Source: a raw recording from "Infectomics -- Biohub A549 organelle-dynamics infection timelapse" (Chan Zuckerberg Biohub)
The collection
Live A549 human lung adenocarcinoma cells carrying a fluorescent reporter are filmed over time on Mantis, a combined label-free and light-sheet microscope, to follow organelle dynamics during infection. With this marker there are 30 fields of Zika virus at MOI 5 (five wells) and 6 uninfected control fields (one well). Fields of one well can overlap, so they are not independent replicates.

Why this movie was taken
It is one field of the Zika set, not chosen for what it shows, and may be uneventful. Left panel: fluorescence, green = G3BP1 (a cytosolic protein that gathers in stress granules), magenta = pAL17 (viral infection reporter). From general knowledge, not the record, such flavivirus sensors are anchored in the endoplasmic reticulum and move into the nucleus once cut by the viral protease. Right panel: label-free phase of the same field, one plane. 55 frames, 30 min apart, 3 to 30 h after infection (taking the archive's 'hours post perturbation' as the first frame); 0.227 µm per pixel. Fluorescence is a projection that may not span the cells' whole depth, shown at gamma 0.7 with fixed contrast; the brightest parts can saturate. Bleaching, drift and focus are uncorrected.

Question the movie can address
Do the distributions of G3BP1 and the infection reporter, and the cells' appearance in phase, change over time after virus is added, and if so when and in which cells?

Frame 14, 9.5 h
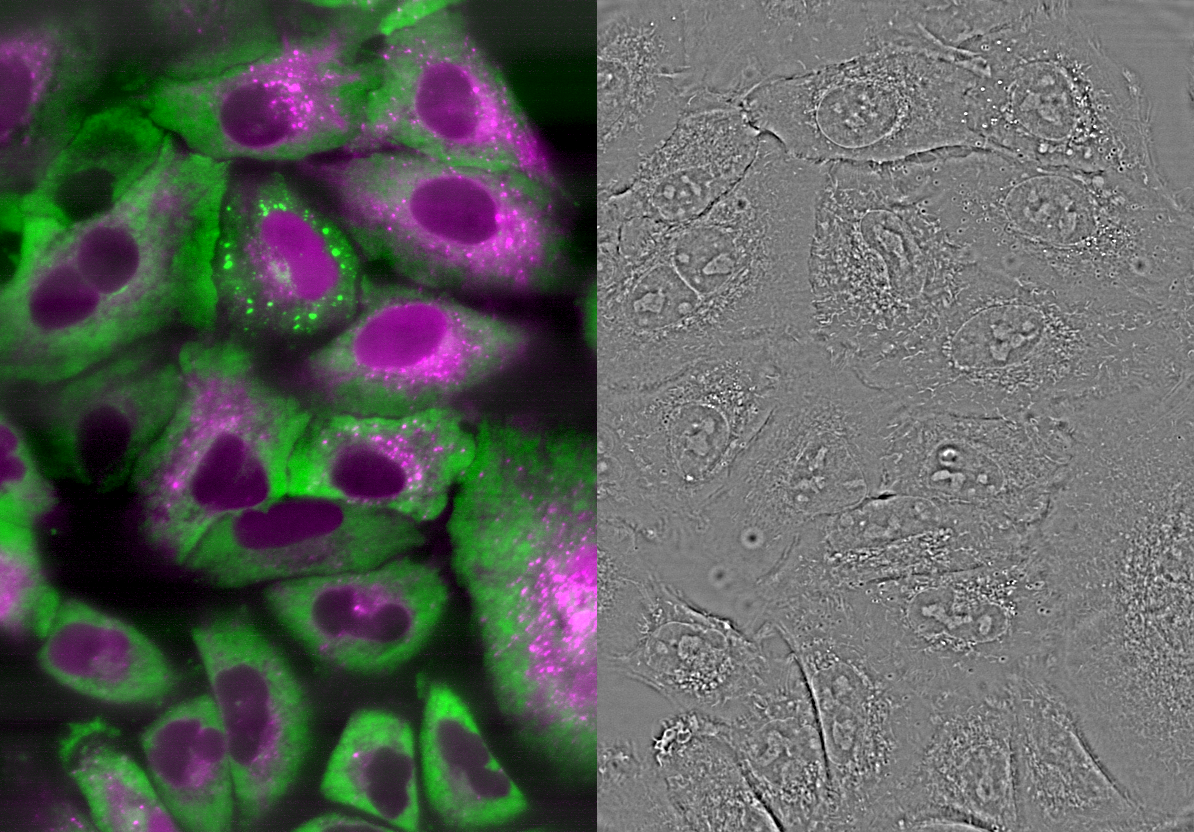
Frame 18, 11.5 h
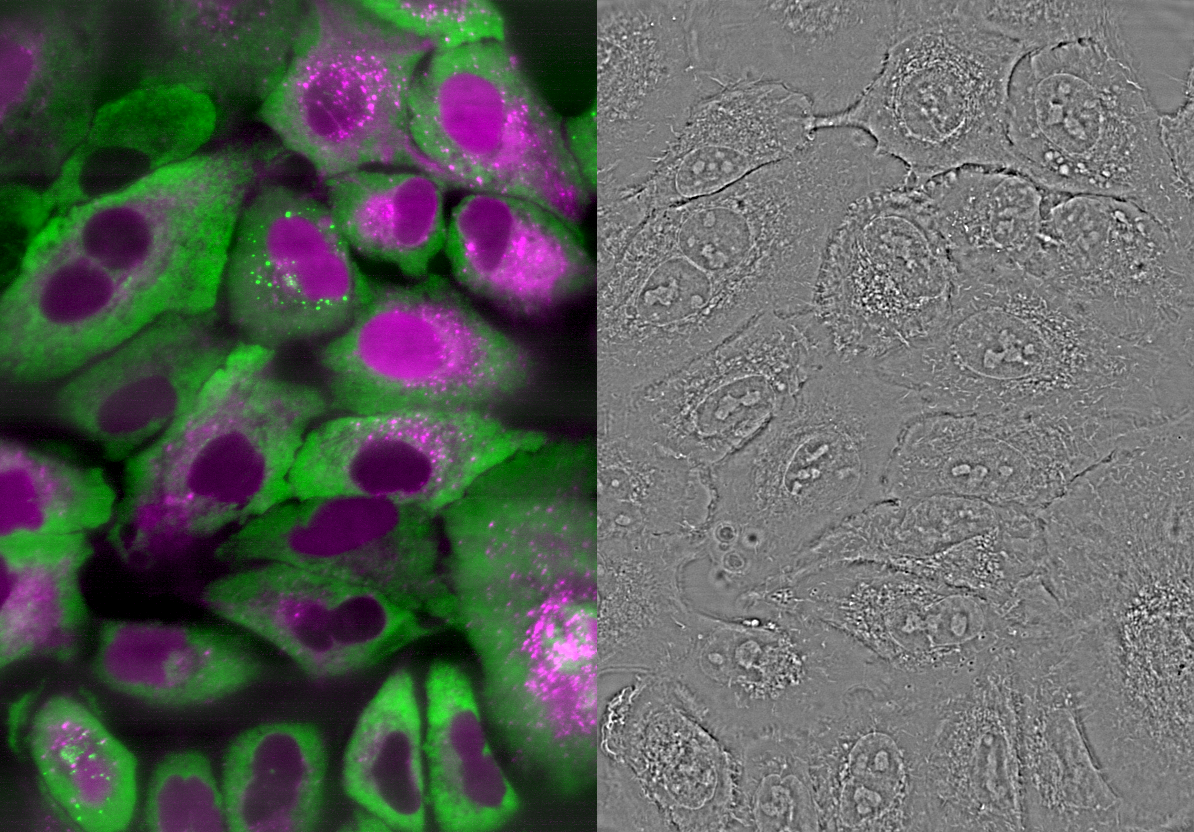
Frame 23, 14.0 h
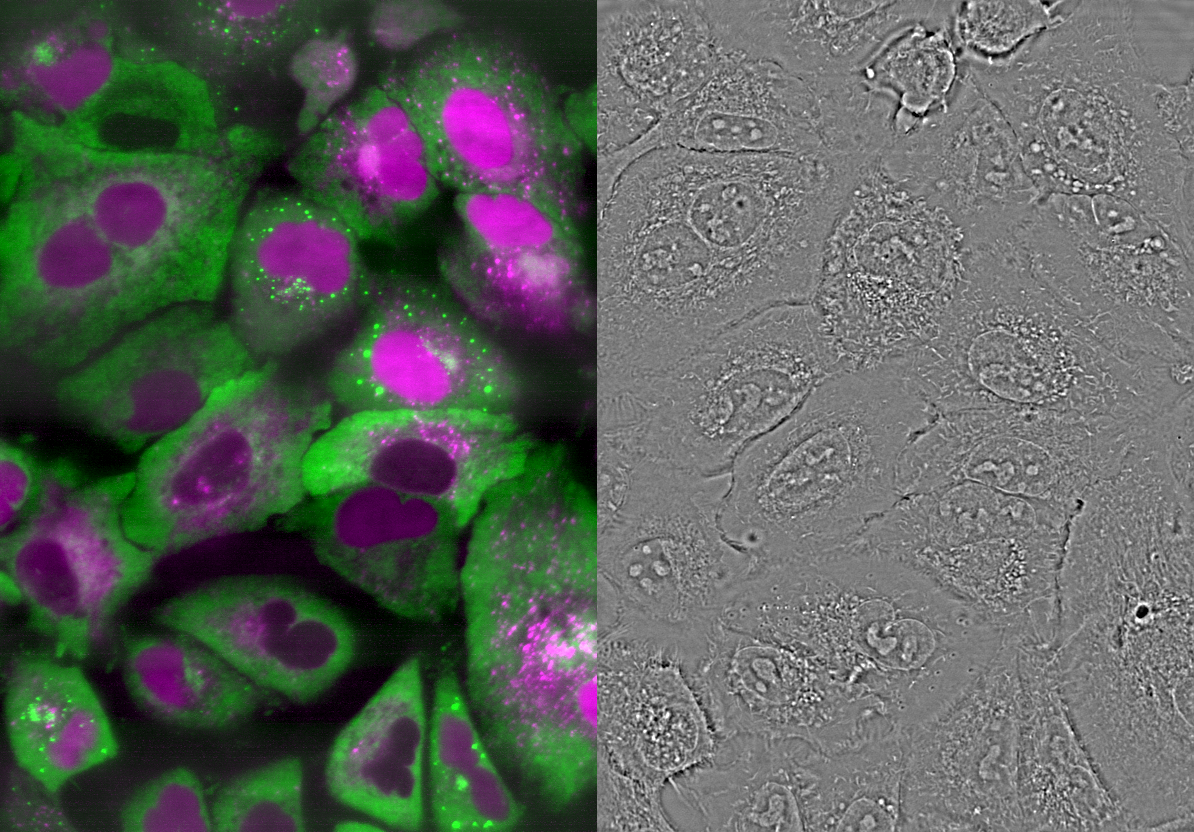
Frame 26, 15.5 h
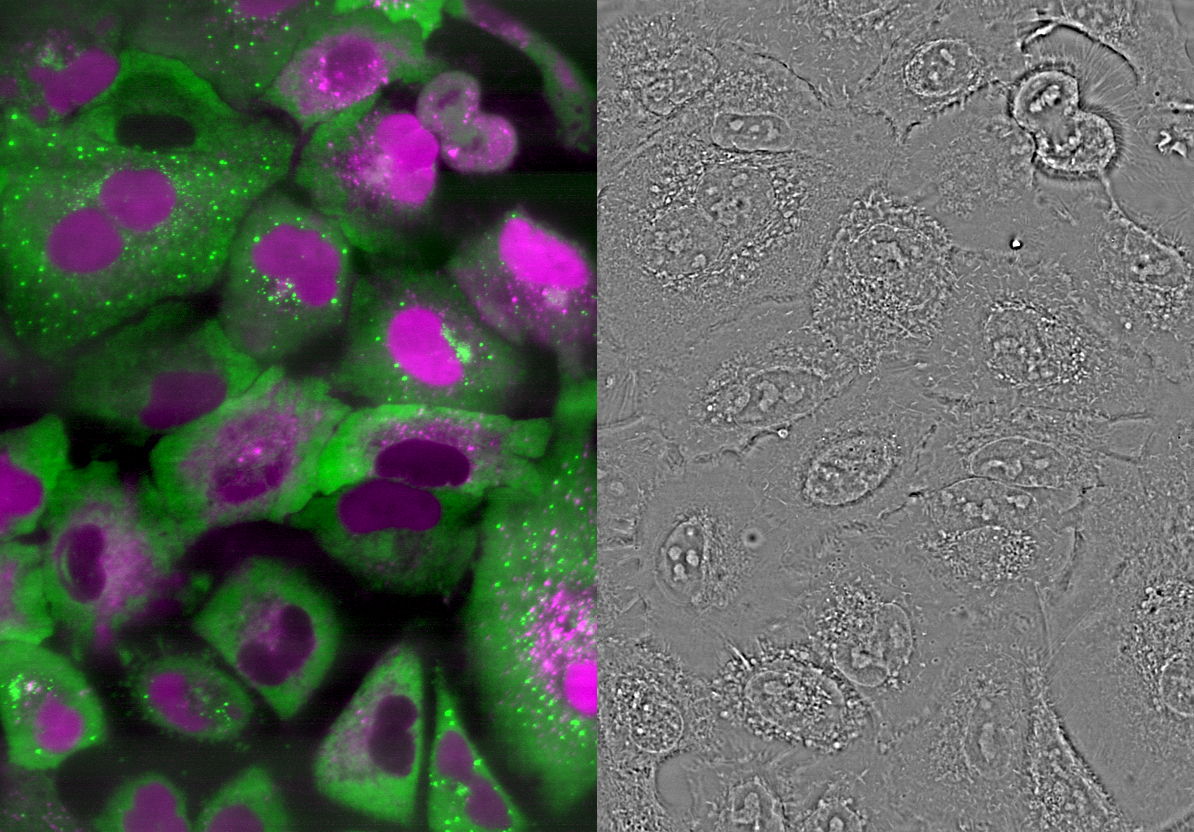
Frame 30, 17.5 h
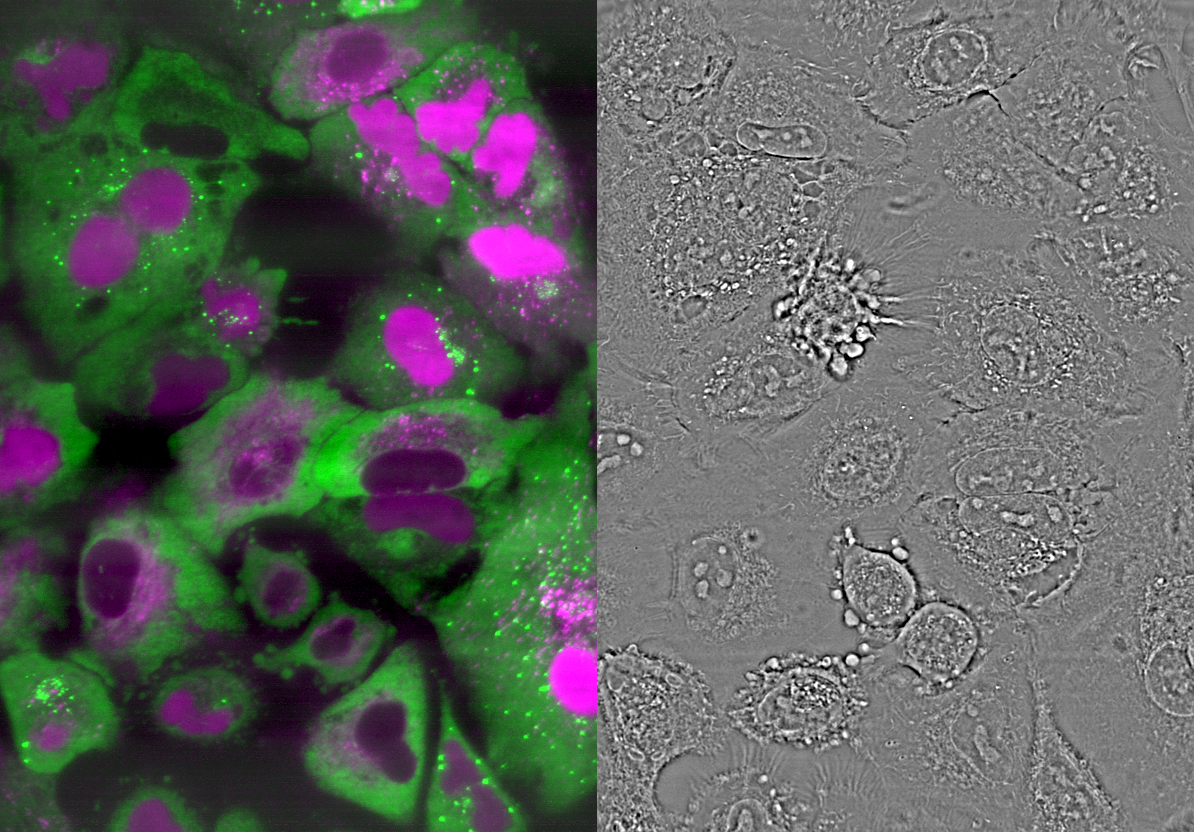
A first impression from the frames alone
A juxtanuclear G3BP1 patch with a concave nucleus recurs in separate infected-looking cells. Frames: a patch lies in the nuclear indentation of the first responder from 9.5 h and of the second candidate from 14 h. The upper-right cell has a round G3BP1 mass beside a lobed nucleus at 17.5-25 h. The right-edge nucleus goes from oval to a bar or crescent next to its patch between 17.5 and 22 h. Knowledge: in Zika-infected Huh7 cells G3BP1 colocalises with double-stranded RNA (PMC6613768), and Zika replication factories are known to form beside the nucleus. Inference: G3BP1 may be a live marker of the replication factory, whose growth deforms the nucleus. It could also be an aggresome or granules gathered at the centrosome.

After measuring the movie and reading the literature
G3BP1 gathers beside some nuclei during Zika infection
In about a quarter of the Zika-infected lung cells scored at 21.5 h (11 of 44), and in none of 21 uninfected cells, the protein G3BP1 forms a patch beside the nucleus; the nucleus is often dented there, but dented nuclei are also common without infection.

The first reader saw a G3BP1 patch beside the nucleus in several infected-looking cells, in a nuclear indentation, and proposed that it marks the Zika replication factory, whose growth deforms the nucleus.

What is missing comes first. No viral RNA, viral protein or centrosome marker was imaged, so neither the patch's identity nor the cause of the dent can be tested here. One available test went against the claim: nuclei with patches are not significantly more concave than uninfected ones.

The patch is real. All four named cells have it: it appears within an hour in the first responder (1.0 to 2.4-fold) and rises to 3-4.6-fold in the others. In shuffled crops at 21.5 h, I found a patch in 11 of 44 Zika cells, spread over all four wells, and in 0 of 21 control cells from one well. It is therefore tied to infection here but present in only a minority of bright-nucleus cells at that time.

The dent is weaker. Concave nuclei accompany 7 of 11 patches, against 6 of 28 patch-free infected cells (p = 0.022), but 8 of 21 uninfected nuclei are also concave (p = 0.27), and measured solidity does not differ. Strong granule peaks face concave edge more than chance in Zika (0.57 against 0.32), not in controls (0.33 against 0.30); the infection reporter's peak is biased too (0.51), so both may follow the centrosome/ER zone. Of nine cells followed, two show patch before dent, one gains both together, two are unclear and four cannot be ordered. Pushing by the compartment is thus possible, not shown.

My earlier suggestions of a fixed smooth-to-granular sequence and of reporter loss from the patch do not hold across cells and are withdrawn.

The nearest work is PMC8699624: Zika builds a toroidal or spherical viroplasm at the centrosome beside a typically bean-shaped nucleus. G3BP1 colocalises with dsRNA in infected Huh7 cells (PMC6613768), and in A549 cells Zika vesicles gather at the microtubule organising centre as aggresome-like bodies (PMC13288479). The reader's 'factory' and 'aggresome' may thus be one object. Some granules may instead be stress granules or RNase L bodies (PMC10830107).

I confirm the observation and partly support the interpretation: the patch is probably the viroplasm region (about 70%), by place, shape and timing; that it deforms the nucleus is unproven (about 40%). What remains new is a live G3BP1 time course in A549 cells. Tracking patch onset and facing curvature in all 30 Zika fields, with dsRNA, NS3 and pericentrin stains at the end, would settle it. Projection could distort contact and dent depth, but not explain the patch's absence in controls.

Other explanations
1. Stress granules or RNase L-dependent bodies gathered at the centrosome. For: WT A549 cells form G3BP1-positive RNase L bodies with dsRNA; scattered puncta accompany the patch; the first responder, second candidate and C5b have granular patches. Against: smooth round bodies in upper-right, C5a, C5c, D5a. About 25% as the whole explanation.
2. Aggresome. For: Zika/WNV vesicles in A549 form aggresome-like bodies at the MTOC in a vimentin cage. Mostly the same place as the viroplasm and not separable here; an aggresome without viral replication, about 5%.
3. Thickness or ordinary Golgi/ER zone. For: first-responder and early right-edge patches are enriched in both channels (red 2.4-3.0). Against: upper-right, C5a, C5c and D5a reach 3-5x green at red about 0.7-1.6. Under 5% for mature patches.
4. Dent unrelated to the patch: pre-existing A549 lobing, shrinkage, crowding or dying cells. For: 8 of 21 control nuclei concave, no solidity difference. Against: 7/11 against 6/28 within infected cells and two cells with patch first. About 60%.

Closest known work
Nearest: PMC8699624 (opened), Zika viroplasm in SNB19 cells, toroidal or spherical beside the nucleus (79% of infected cells at 24 h, 23% at 12 h), nucleus typically bean-like. Same place, shape, timing, dent; differs: another cell type, mainly fixed, no G3BP1 in passages read.
PMC6613768 (opened): G3BP1 colocalises with dsRNA in Zika-infected Huh7, MOI 5, and associates with isolated replication complexes. Same protein and virus; fixed; nuclear shape not treated in passages read.
PMC13288479 (opened): WNV/ZIKV vesicles cluster at the MTOC in A549 as aggresome-like bodies; G3BP1 stained for WNV as SG marker. Same cells; passages read do not place G3BP1 in the compartment.
PMC10754076 (opened): live Zika ER clusters converge into perinuclear compartments; ER marker, not G3BP1.
PMC13517270 (opened): NS3 alone builds a similar structure at the nuclear periphery; first part read.
PMC10830107 (opened): A549 RNase L bodies; G3BP1-dependent Zika RNA condensation correlates with disrupted replication organelles, the opposite functional reading.
PMC9640912 (abstract only): live protease-activated ER reporter in dengue.
LEFT AS NEW: live G3BP1 time courses of the patch in A549 cells, and its prevalence here.

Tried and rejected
Could the data handling produce it? Projection can superpose a body above or below the nucleus, make granules at different heights look clustered and flatten a bent nucleus, so contact and dent depth are uncertain; it should act alike on controls, which show no patch. Gamma was inverted before ratios. Nuclear magenta saturates late, which can enlarge masks; the green ratios are less affected. 30-min sampling cannot order events closer than that. Excerpts were chosen for visible patches; only checks were shuffled.
Weak methods: early segmentation took in perinuclear reporter and gaps; a check gave no output. A check's alignment lacked a chance baseline and mishandled ties; redone in a check with different masks for Zika and control, so compare each only with its own chance level. For all Zika nuclei the rank was 0.43 against 0.32. The automatic patch detector (98-177 hits per Zika movie, 37 and 48 control) hits many cytoplasmic wedges and is not used for counts. In a check some masks merge nuclei (C5a f16-20, f28) and the B5a marker misses the patch before f44. Whole-field puncta density peaks at 80 per 100,000 px of cell in the main movie against a maximum of 27 in controls.

